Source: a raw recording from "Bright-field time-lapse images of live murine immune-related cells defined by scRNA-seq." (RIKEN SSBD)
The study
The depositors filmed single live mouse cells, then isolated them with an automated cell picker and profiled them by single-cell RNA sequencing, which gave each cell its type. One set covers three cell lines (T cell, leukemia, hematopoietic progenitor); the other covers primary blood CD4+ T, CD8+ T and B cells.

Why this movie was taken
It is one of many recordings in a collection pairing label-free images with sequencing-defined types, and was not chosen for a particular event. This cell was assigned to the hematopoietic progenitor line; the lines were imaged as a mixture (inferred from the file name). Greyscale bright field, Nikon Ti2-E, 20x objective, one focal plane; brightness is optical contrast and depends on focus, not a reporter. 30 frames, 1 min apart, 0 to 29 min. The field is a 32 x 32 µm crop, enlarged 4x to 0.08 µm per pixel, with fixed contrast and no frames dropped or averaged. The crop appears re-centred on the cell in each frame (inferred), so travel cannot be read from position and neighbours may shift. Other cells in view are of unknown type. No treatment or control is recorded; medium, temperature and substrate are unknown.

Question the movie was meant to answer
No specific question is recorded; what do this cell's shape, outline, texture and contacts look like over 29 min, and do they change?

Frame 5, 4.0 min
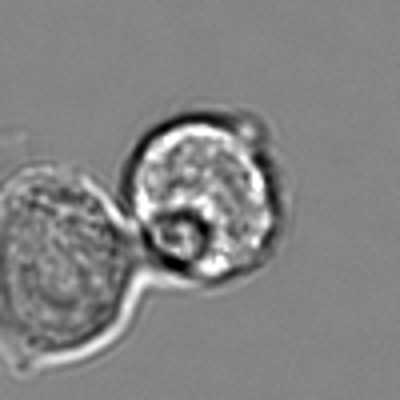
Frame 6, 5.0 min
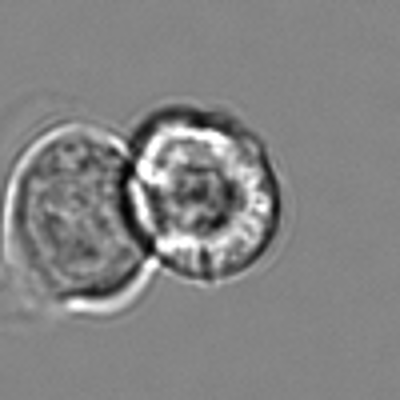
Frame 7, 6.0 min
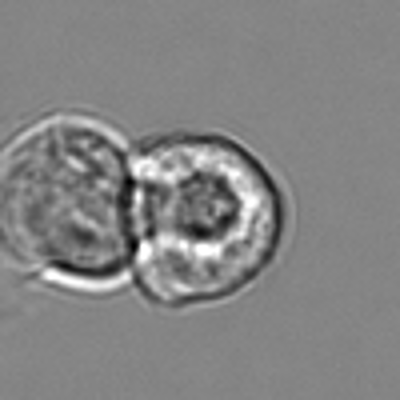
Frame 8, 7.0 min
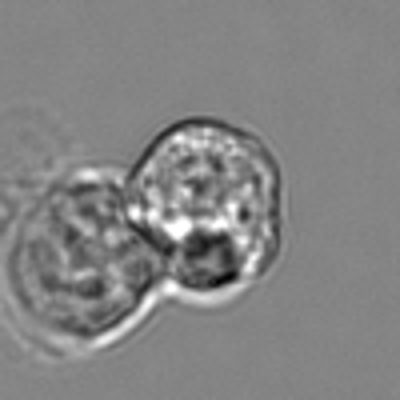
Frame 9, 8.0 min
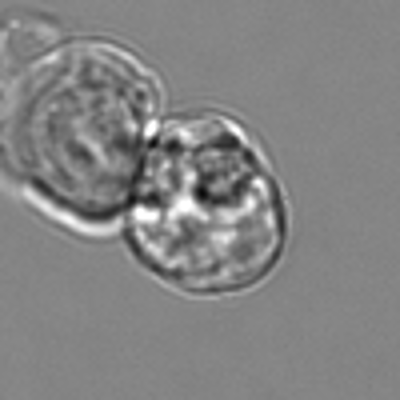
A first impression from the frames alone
The rear lobe seems to lift or indent its partner for about seven minutes, then slides out intact. Seen: the neighbour's rim contrast inverts at 3 min while the polarised cell's stays the same. A dark rounded body about 5 µm wide lies inside the neighbour's outline from 4 min, sits near its centre at 5-6 min, and changes flank between 7 and 8 min. It emerges as a knob at 10-11 min, when the neighbour's rim contrast matches its partner's again. Inference: the neighbour rode up on a raised uropod-like lobe and slid off. Alternatively, the lobe pushed a reversible pocket into the neighbour, an entry that did not complete. The first reading would mean that a rear appendage bears and repositions another cell. One focal plane cannot separate over, under and into.

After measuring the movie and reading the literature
A round cell seems to ride over a tail
In one film of one cell pair, a round cell appears to rise for about eight minutes while the knob-like tail of a crawling cell passes beneath it, then settles back beside the tail with both cells looking intact; the depth order is inferred from focus, not measured.

No z-stack or raw field exists here, so the order in depth is inferred, from one event in one cell pair.

A crawling cell with a knob-like rear lobe stays in contact with a round neighbour. The neighbour's outer fringe is dark in 8 of 8 frames at 3-10 min and bright in 17 of 17 other measured frames, and this survives random changes to my hand-placed centres and thresholds. The partner's rim stays clearly bright in 6 of those 8 frames and is near zero in 2, so the field did not lose focus. The lobe is dark in 7 of 7 frames inside the neighbour's outline, passes near its centre at 5-6 min, changes flank between 7 and 8 min, and comes out as a knob.

Could the data's form have made this? A single transmitted-light plane adds overlapping cells together, so 'inside the outline' need not mean inside the cell; that is the likely meaning here. Cropping, re-centring, bicubic enlargement and fixed contrast move or rescale the whole frame and cannot invert one cell's rim. One-minute sampling hides the motion between frames.

Simulated images separate some readings. A neighbour raised over the lobe gives a dark rim and a dark disc. A lobe on top, or deep in a cell that is not raised, fails. But a dent from below fits at some focus settings, with a half-buried lobe or a dense lobe in a low pocket, and a tall neighbour standing on the floor can invert its rim without leaving it. Two measurements sit badly with a simple lift: rim strength does not follow the lobe's position (rho -0.21, n 7), and inversion begins before the lobe is seen inside.

I therefore hold that the neighbour sat higher with the lobe beneath it (about 80%), dented or not. What raised it is untested; the lobe need not itself be raised.

Recurrence is untestable: 0 of 5 other movies hold a cell pair. A similar knob appears in 1 of 3 progenitor movies opened. The crop switches between the two cells, so I make no claim about progenitors as a type.

The record does not mention this. The nearest paper opened shows stable uropod contacts between T cells; the part left as new is one apparent ride over such a lobe. It is probably an ordinary crossing of soft cells, of modest interest.

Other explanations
1. Lobe in a dent or low pocket of a raised neighbour, about 20% (counted within the 80% above). For: half-indented and dense-lobe low-pocket models give both signs. Against: the match holds at fewer focus settings.
2. Deep pocket at mid-height, about 7%. For: the lobe is wholly inside the outline and comes out intact. Against: without lift the rim stays bright even for a dense lobe that looks dark (diff -10 to -26%, rim +4 to +15); with lift the lobe loses its dark contrast (diff -14 to +15%).
3. Neighbour elongated upward without leaving the floor, lobe passing under its edge, about 8%. For: tall model inverts at two of four settings. Against: lateral radius shows no clear change (5.9-6.9 µm inverted, 5.9-7.7 µm otherwise), and the lobe reaches its centre.
4. Lobe on top, about 2%. Against: predicts a bright spot and a bright rim.
5. Focus drift, under 2% (partner clearly bright in 6 of 8 frames).
6. Organelle or vacuole, about 1%. Against: similar in size and darkness to the free lobe, and it emerges as the lobe.
Own detachment of the neighbour with the lobe sliding under cannot be separated from riding up.

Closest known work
Nearest opened: PMC2965768 (passages): living polarised T cells keep stable contacts with other T cells through the uropod over 20 min, and earlier uropod-mediated contacts are cited. Same: rear appendage as lasting contact site. Left as new: one instance of the partner apparently lying over the rear lobe and coming off it, in an unlabelled mixed culture.
PMC13273321 (passages): cell-on-cell migration modelled for fly germ cells on epithelium. Same: a cell as substrate. Differs: no blood cells or uropod.
PMC3824662 (passages): immune cells inside tumour cells; says internalised cells can be released intact. Relevant to the pocket rivals only; whole-cell entry.
PMC4800500, PMC5810271 (abstracts only): T cells crawl on and under endothelial layers.
PMC9090490 (abstract only): 3D T-cell shape including the uropod; no partner cell.

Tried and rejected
Focus drift. Lobe on top and deep mid-height pocket, disfavoured by simulation. Hand-placement error as the source of rim inversion or flank change, rejected. 'Raised lobe' read from blur, dropped. Height from grey levels not attempted: condenser aperture and scaling unknown. Expected link between lobe position and rim strength: tested, absent. Earlier claim that only lobe-under arrangements without denting fit: withdrawn after a check. One search was refused, so piggyback and aggregation papers were not searched.

